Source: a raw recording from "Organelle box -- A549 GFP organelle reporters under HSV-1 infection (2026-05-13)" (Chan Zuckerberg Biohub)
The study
Live A549 human lung adenocarcinoma cells, each well carrying one GFP-tagged organelle marker, were left uninfected or infected with mCherry-tagged herpes simplex virus 1 (HSV-1) at MOI 3 and imaged on a spinning-disk confocal.

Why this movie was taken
It is one of 9 uninfected control fields (well A4) for the VPS35 marker, to be compared with 15 infected fields (well B4); it was not chosen for what it shows. Four panels of one field: top left, GFP-tagged VPS35 (retromer / endosomes), maximum projection that may not span the whole cell depth; top right, label-free phase reconstructed from brightfield, one plane; bottom left, the virus's mCherry channel, one plane (no virus was added to this well); bottom right, Hoechst (DNA), one plane. Eight frames, at 0, 3, 6, 9, 12, 15, 18 and 21 h after virus was added to the infected wells; 0.352 µm per pixel. Cells can move, divide or detach unseen between frames. Fluorescence has fixed contrast with gamma 0.7 and the brightest parts can saturate; bleaching, drift and focus are not corrected. Fields of one well may overlap and are not independent replicates.

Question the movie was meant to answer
The record states none; as a control, how do the VPS35 signal, the cells and their nuclei look over 21 h without virus, and what, if anything, changes?

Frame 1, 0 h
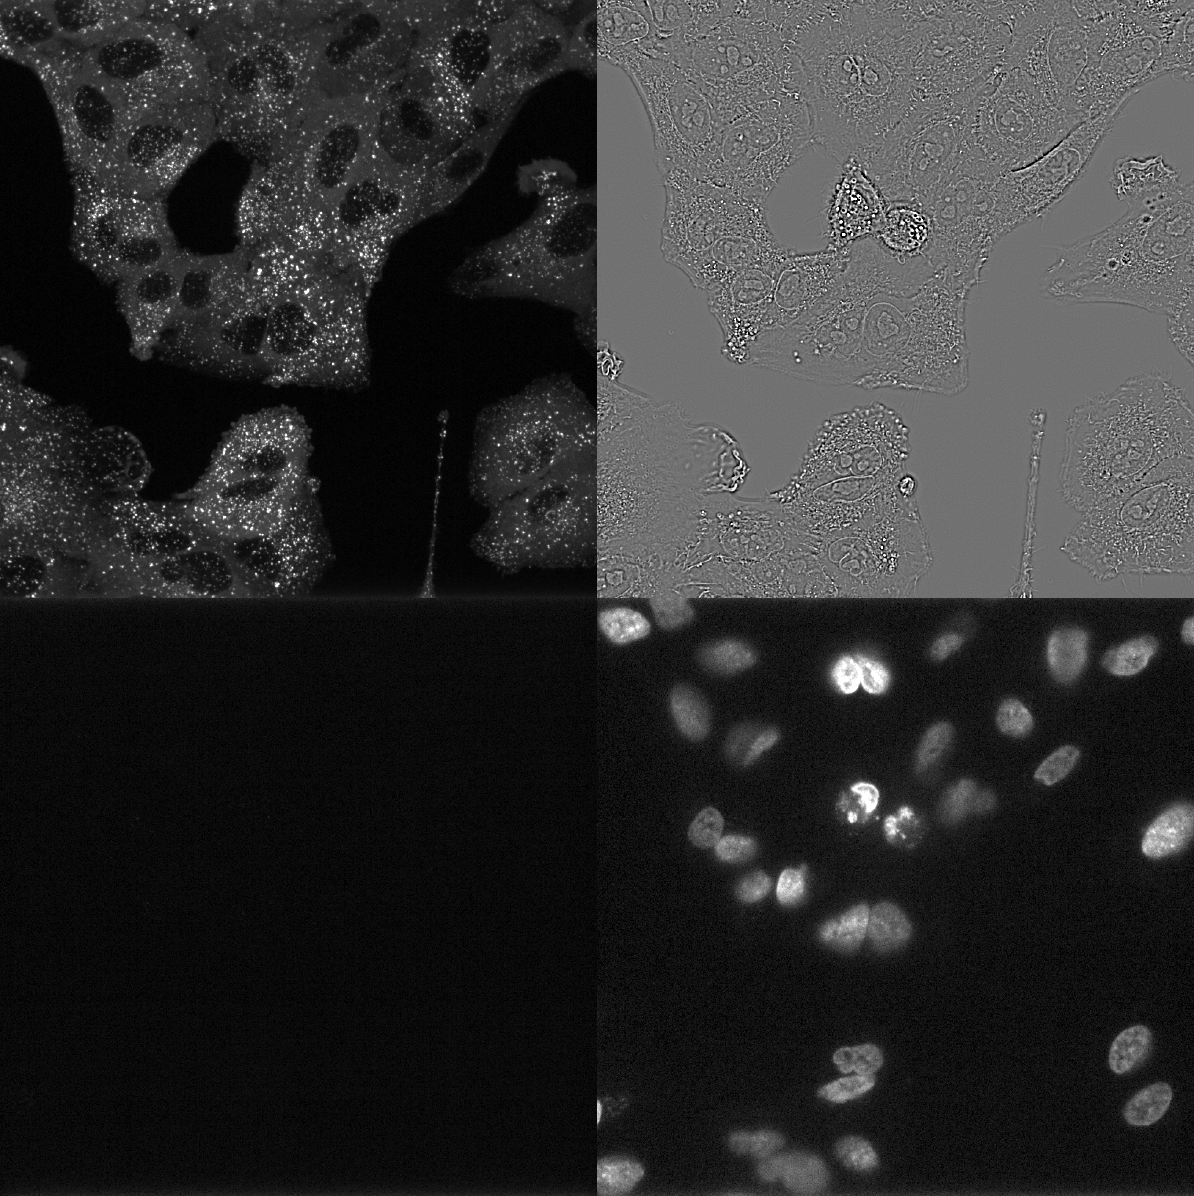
Retromer is the trimer VPS35-VPS26-VPS29, and other work shows that it cycles between the cytosol and endosomes, where Rab7 and sorting nexins such as SNX3 recruit it [PMC6031384]. There it sorts cargo away from lysosomal degradation, into carriers bound for the trans-Golgi network or the cell surface. GFP-VPS35 shows both pools here: bright puncta, presumably retromer-coated endosomes, over a diffuse cytosolic haze that is largely excluded from the nuclei. Puncta spread through the cytoplasm, denser around some nuclei, and cells differ in brightness and puncta number. Because this is a projection, puncta over a nucleus may lie above or below it.

These A549 cells grow as cohesive epithelial islands, with about a third of the ground cell-free, so edge cells have room to spread and migrate. A long, thin process reaches into one gap, ends there freely and carries VPS35 signal. Most nuclei are smooth and oval, with nucleoli visible in phase. One tight pair of bright nuclei may be a binucleate cell or recently divided daughters.

Two rounded, granular cells beside the gap inside the large island have clumped, fragmented DNA, probably apoptosis. No virus was added and the mCherry channel is dark, so this death is background. The series will show how endosomes, growth and death vary without HSV-1.

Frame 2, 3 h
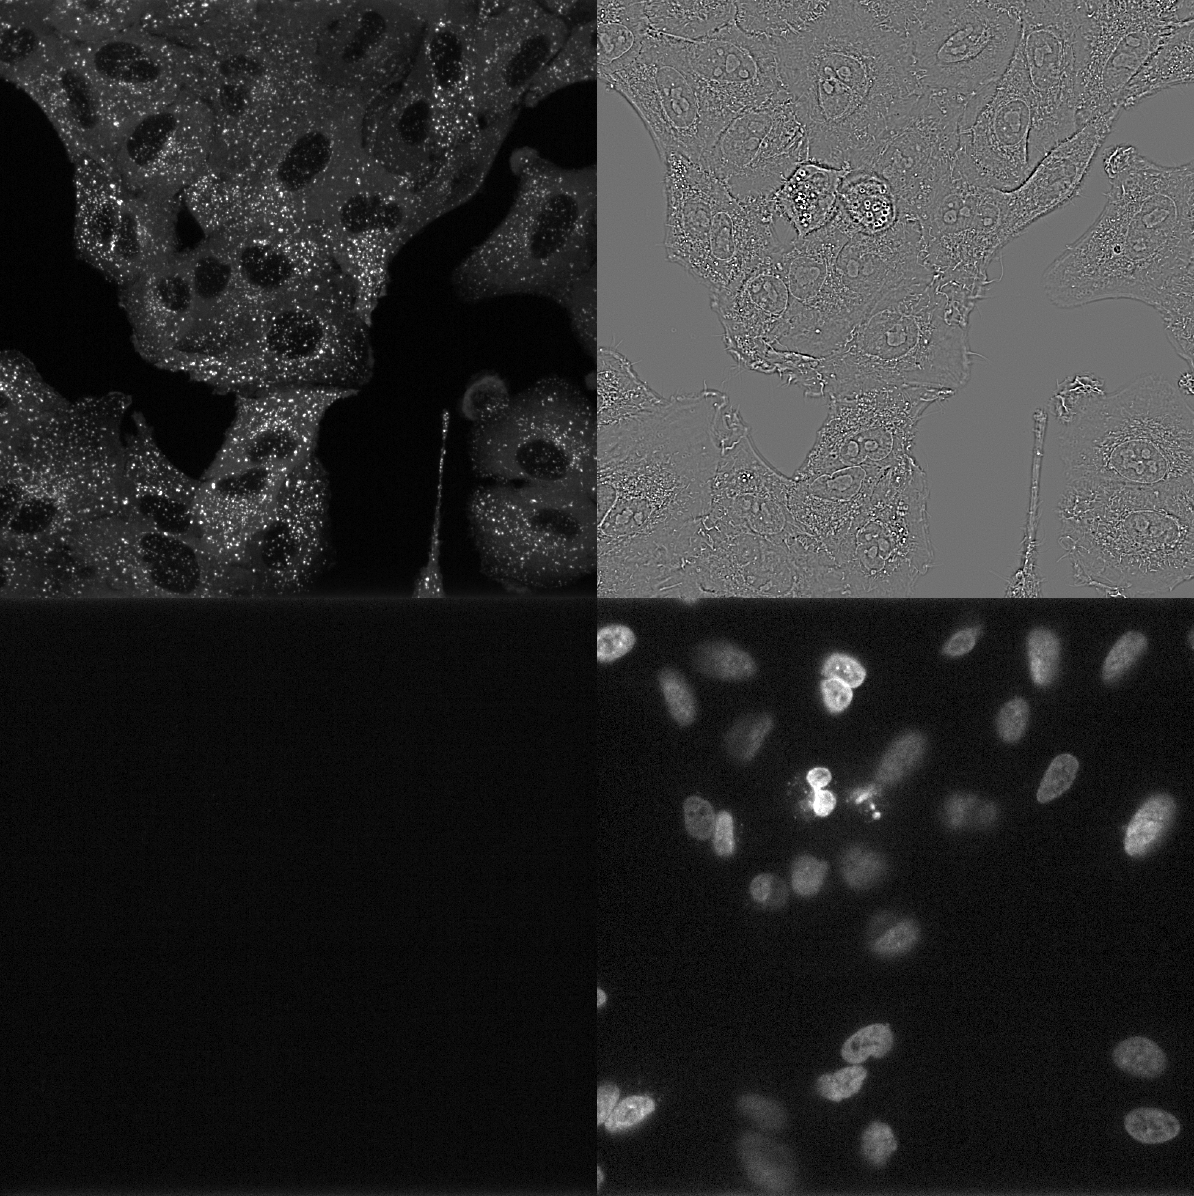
The uninfected epithelium is closing its gaps by cell movement. The hole inside the large island has shrunk from roughly 25 × 40 µm to 8 × 13 µm, about a tenth of its area, as bordering cells moved in. Below it, a VPS35-bright cell of the lower island has advanced about 7 µm along a broad front and met the large island's nearly stationary lower edge, making a bridge. Crawling lamellipodia probably drive this, although a contractile actin cable around the hole could contribute, and actin is not labelled. No mitotic figure is visible in either frame, so spreading and migration explain the closure better than division does.

VPS35 remains punctate over a cytosolic haze, including in the cells that moved, so retromer stays on endosomes while their positions shift.

The two dying cells persist: one now has two compact DNA balls, the other scattered fragments, which strengthens the case for apoptosis. They have shifted by about 15 µm, toward the shrinking hole, perhaps carried by their neighbours. The bright nuclear pair has rotated but stayed together, favouring one binucleate cell. mCherry remains dark.

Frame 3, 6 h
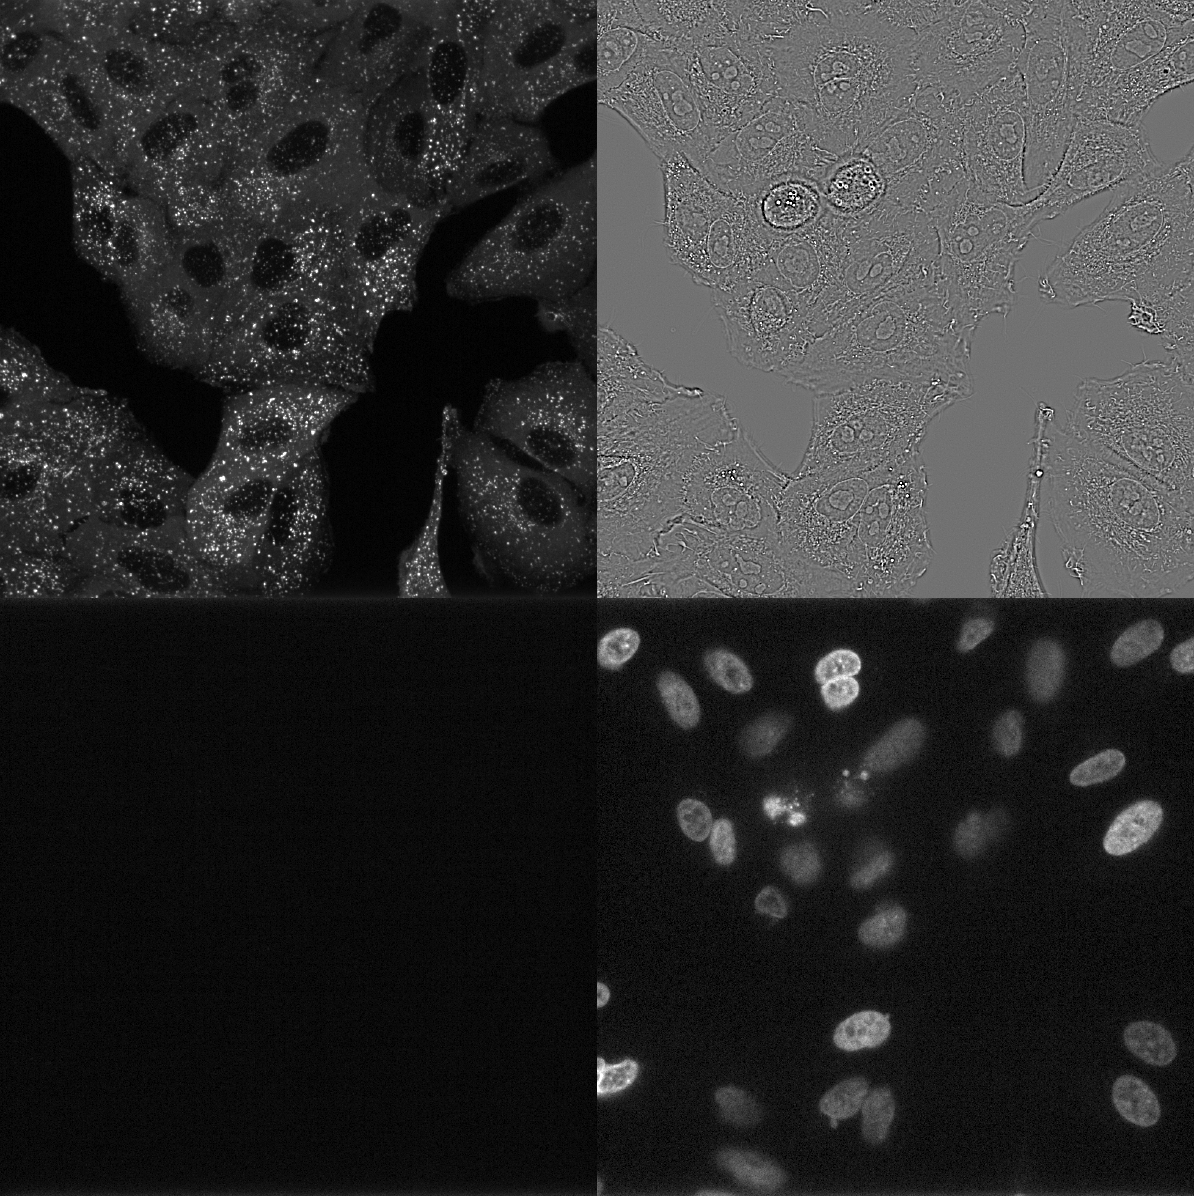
The uninfected epithelium keeps spreading, and the hole inside the large island is now closed: VPS35-positive cytoplasm runs continuously across its former site. At the right, the large island's margin has advanced by up to about 26 µm and joined the neighbouring island, whose facing edge has drawn back slightly; this cuts off a pocket of open ground. Below, the cell with the long process has brought a broader body into view while its tip stayed put, as if pulling toward an anchored front. No mitotic figure is visible, so migration and spreading still explain this best.

Both dying cells have rounded into compact spheres. The two DNA balls of one have broken into irregular clumps, and the other keeps only faint specks, consistent with late apoptosis. The intact VPS35 layer at their position suggests they lie above the sheet, probably extruded as neighbours closed beneath them.

Living cells keep punctate retromer without an obvious redistribution. The bright nuclear pair remains together, and two lower nuclei bear small DNA buds, possibly micronuclei. mCherry stays dark.

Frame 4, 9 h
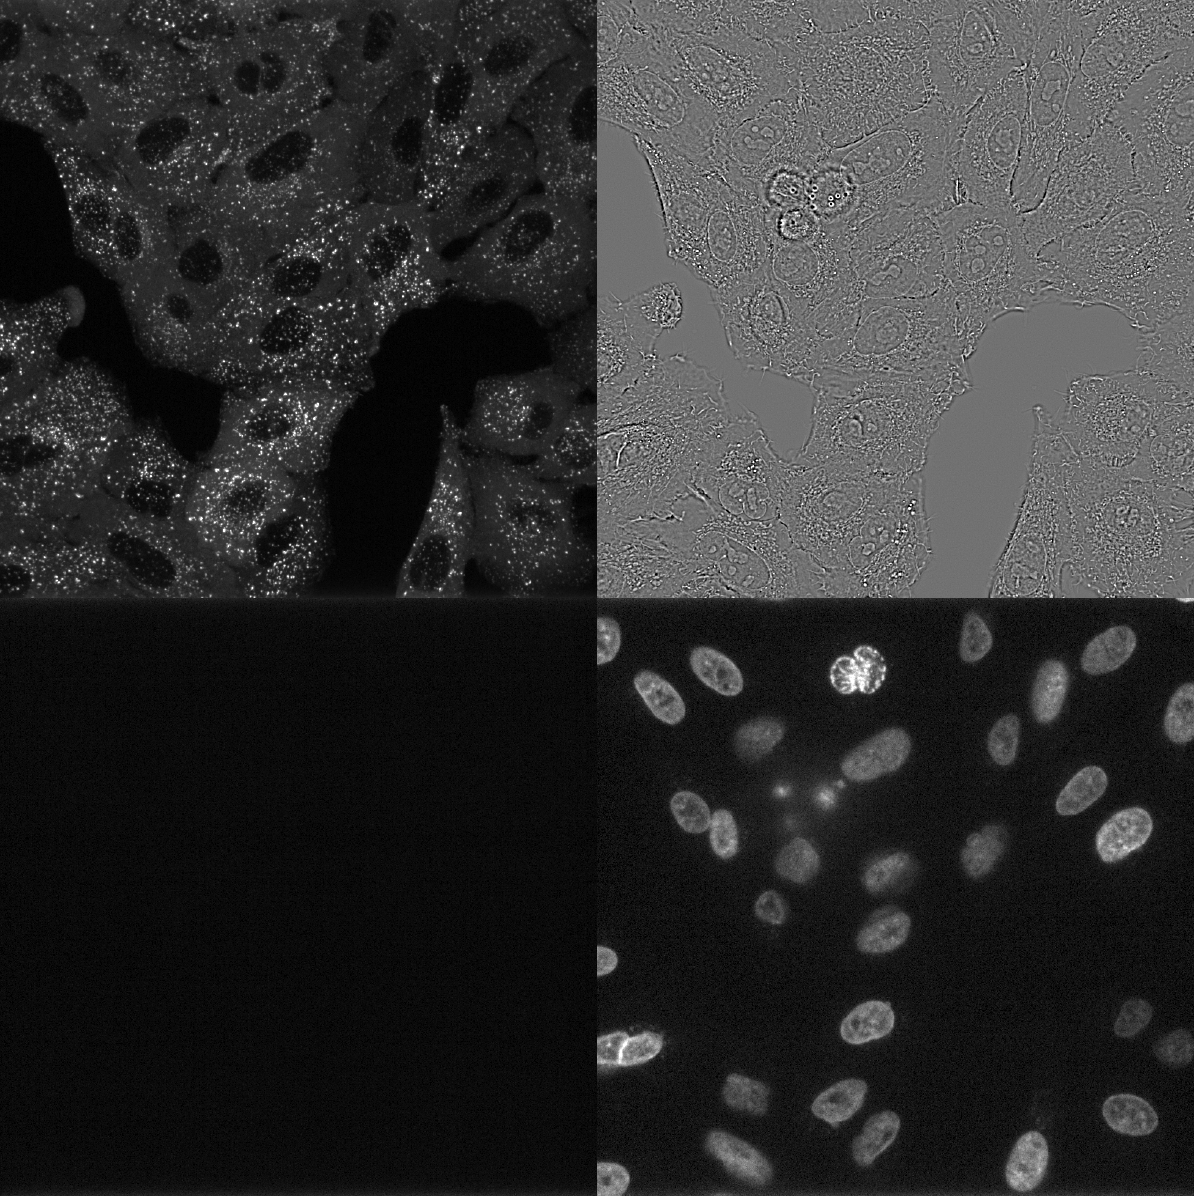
The bright nuclear pair has entered prophase: chromatin in both nuclei has condensed into separate bright threads, and the nucleoli seen earlier are no longer distinct. VPS35 haze is still excluded from two separate nuclear areas, so the envelopes are probably largely intact. The matched timing supports one binucleate cell, because a shared cytoplasm exposes both nuclei to the same cyclin B-CDK1 rise, and phase shows one cell border around the pair with none between. Early apoptosis could also condense chromatin, but the threadlike pattern and still-flat cell argue against it. Retromer in this cell remains punctate.

Division has probably begun elsewhere. In the right-hand island, one nucleus of about 230 µm² has given way to two dim ones of about 130-140 µm², each in its own small VPS35-positive cell: a likely mitosis completed between frames, although a newcomer from outside the field is possible.

Spreading continues. The upper-right gap has filled, and the right-hand islands now enclose the remaining ground there. The cell with the long process has brought its nucleus into view while its tip barely moved, strengthening the anchored-front interpretation.

Two dying spheres have become three smaller ones with blurred, weaker DNA spots, consistent with apoptotic bodies, although focus may contribute to the dimming. The possible micronuclei are less distinct. mCherry remains dark.

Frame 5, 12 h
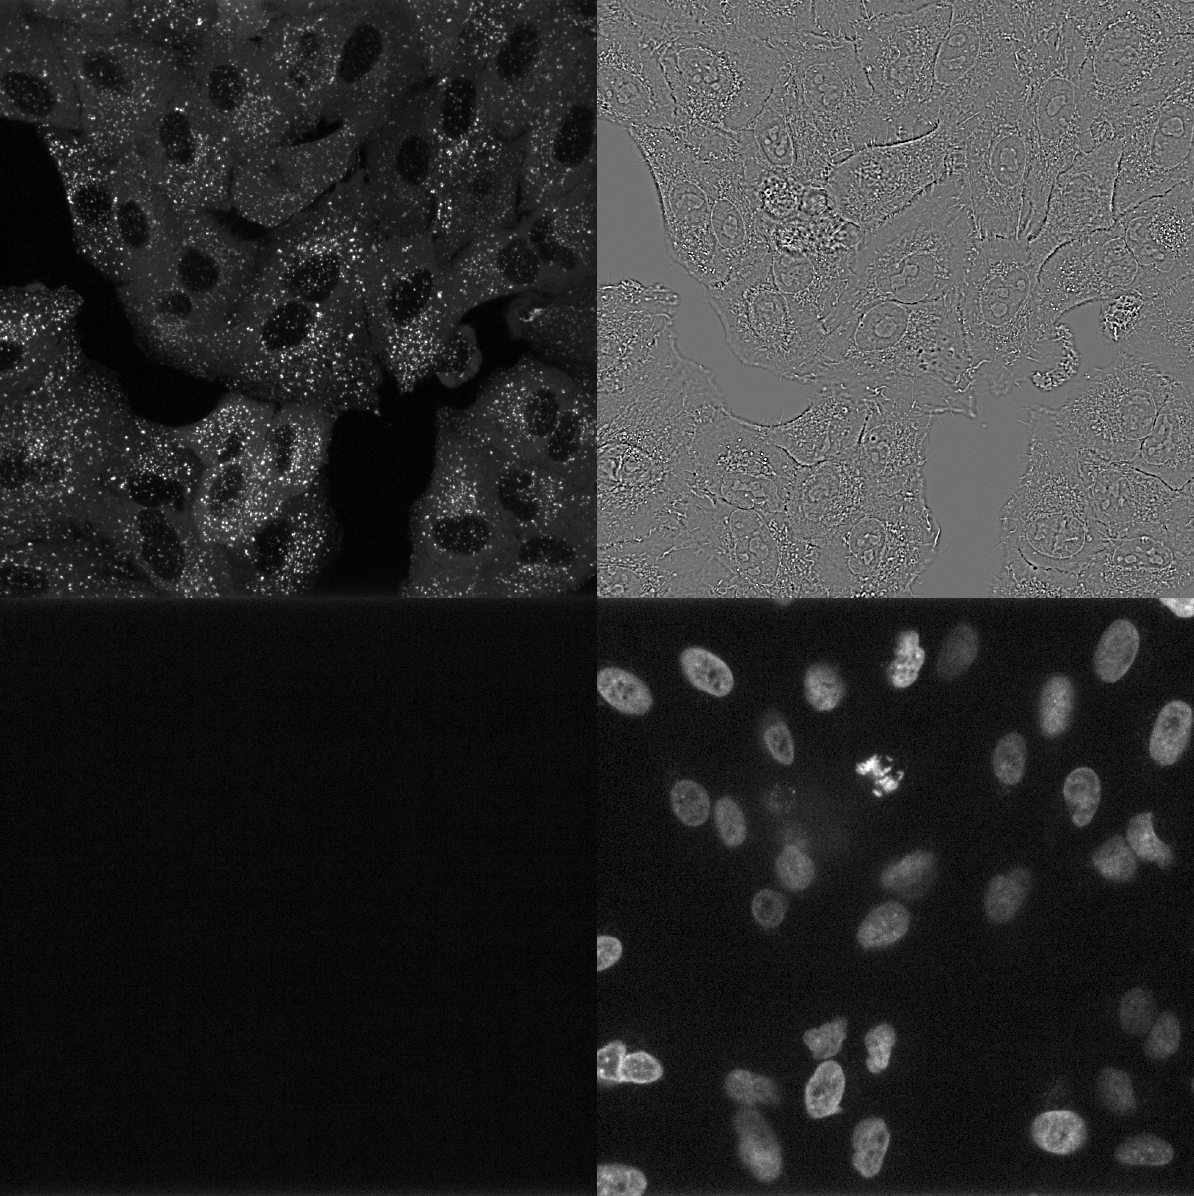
The epithelium is now dividing as well as spreading. In the upper sheet, the prophase binucleate cell has probably divided: its site now holds two separated nuclei with a new cell border between them, one bright and lobed, the other rounder. Two joined nuclei becoming two single-nucleus daughters fits both chromosome sets sharing one bipolar spindle, and in other airway-type cells such divisions often missegregate chromosomes [PMC5355243]; the lobing fits that but does not prove it. Just below, where a large interphase nucleus lay, a cell has scattered condensed chromatin and no VPS35-free nuclear shadow, as expected once the envelope breaks down. It is probably in disordered prometaphase; apoptosis is less likely because the cell is still spread.

Nuclear pairs have replaced single nuclei in the lower island and twice at the right, suggesting three more unseen divisions. Retromer puncta persist in the probable daughters.

The cell with the long process has merged into a broad sheet, narrowing the gap. Above it, the facing margins carry two curled, VPS35-positive lobes without DNA. Similar lobes have edged the islands since the start, so these are probably ruffling or retracting lamellae rather than dying cells. The old apoptotic bodies have nearly lost their DNA signal. mCherry remains dark.

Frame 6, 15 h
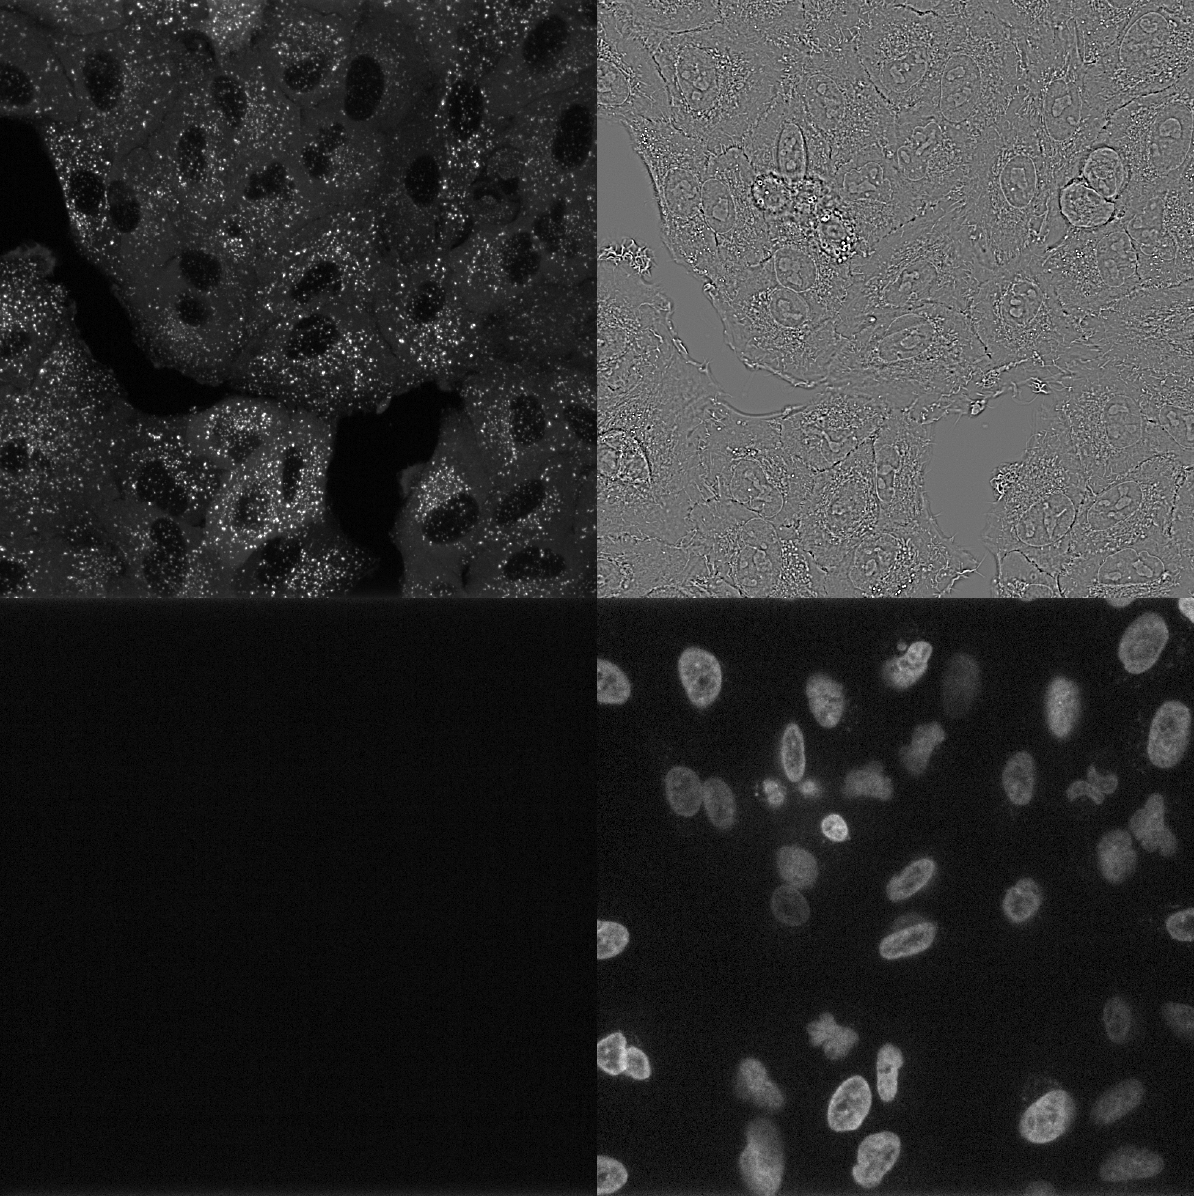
Division has continued in the uninfected sheet, and one uncertain cell has declared itself. Where scattered condensed chromatin lay at 12 h, two separate decondensed nuclei now sit in VPS35-free shadows, so that cell was in mitosis, not dying, and nuclear envelopes have re-formed. To the right, one interphase nucleus has given way to two touching, still-rounded cells with thin, curved nuclei: daughters in probable late telophase or early G1. A whole mitosis fits between frames, so unseen divisions are likely.

Several probable daughters have lobed nuclei. The bright lobed nucleus in the upper sheet now has a small DNA body beside it, probably a micronucleus, strengthening the case for missegregation. Its sister from the binucleate division, across the border that formed by 12 h, is irregular but has no such body. The dim, smooth nucleus on its other side belongs to a bystander that already lay outside the binucleate cell's border at 9 h.

DNA is again clear in the dying cluster, including one compact ball, so the earlier loss was probably partly focus; a new death is possible. The sheet is still closing its gaps, retromer stays punctate, and mCherry stays dark.

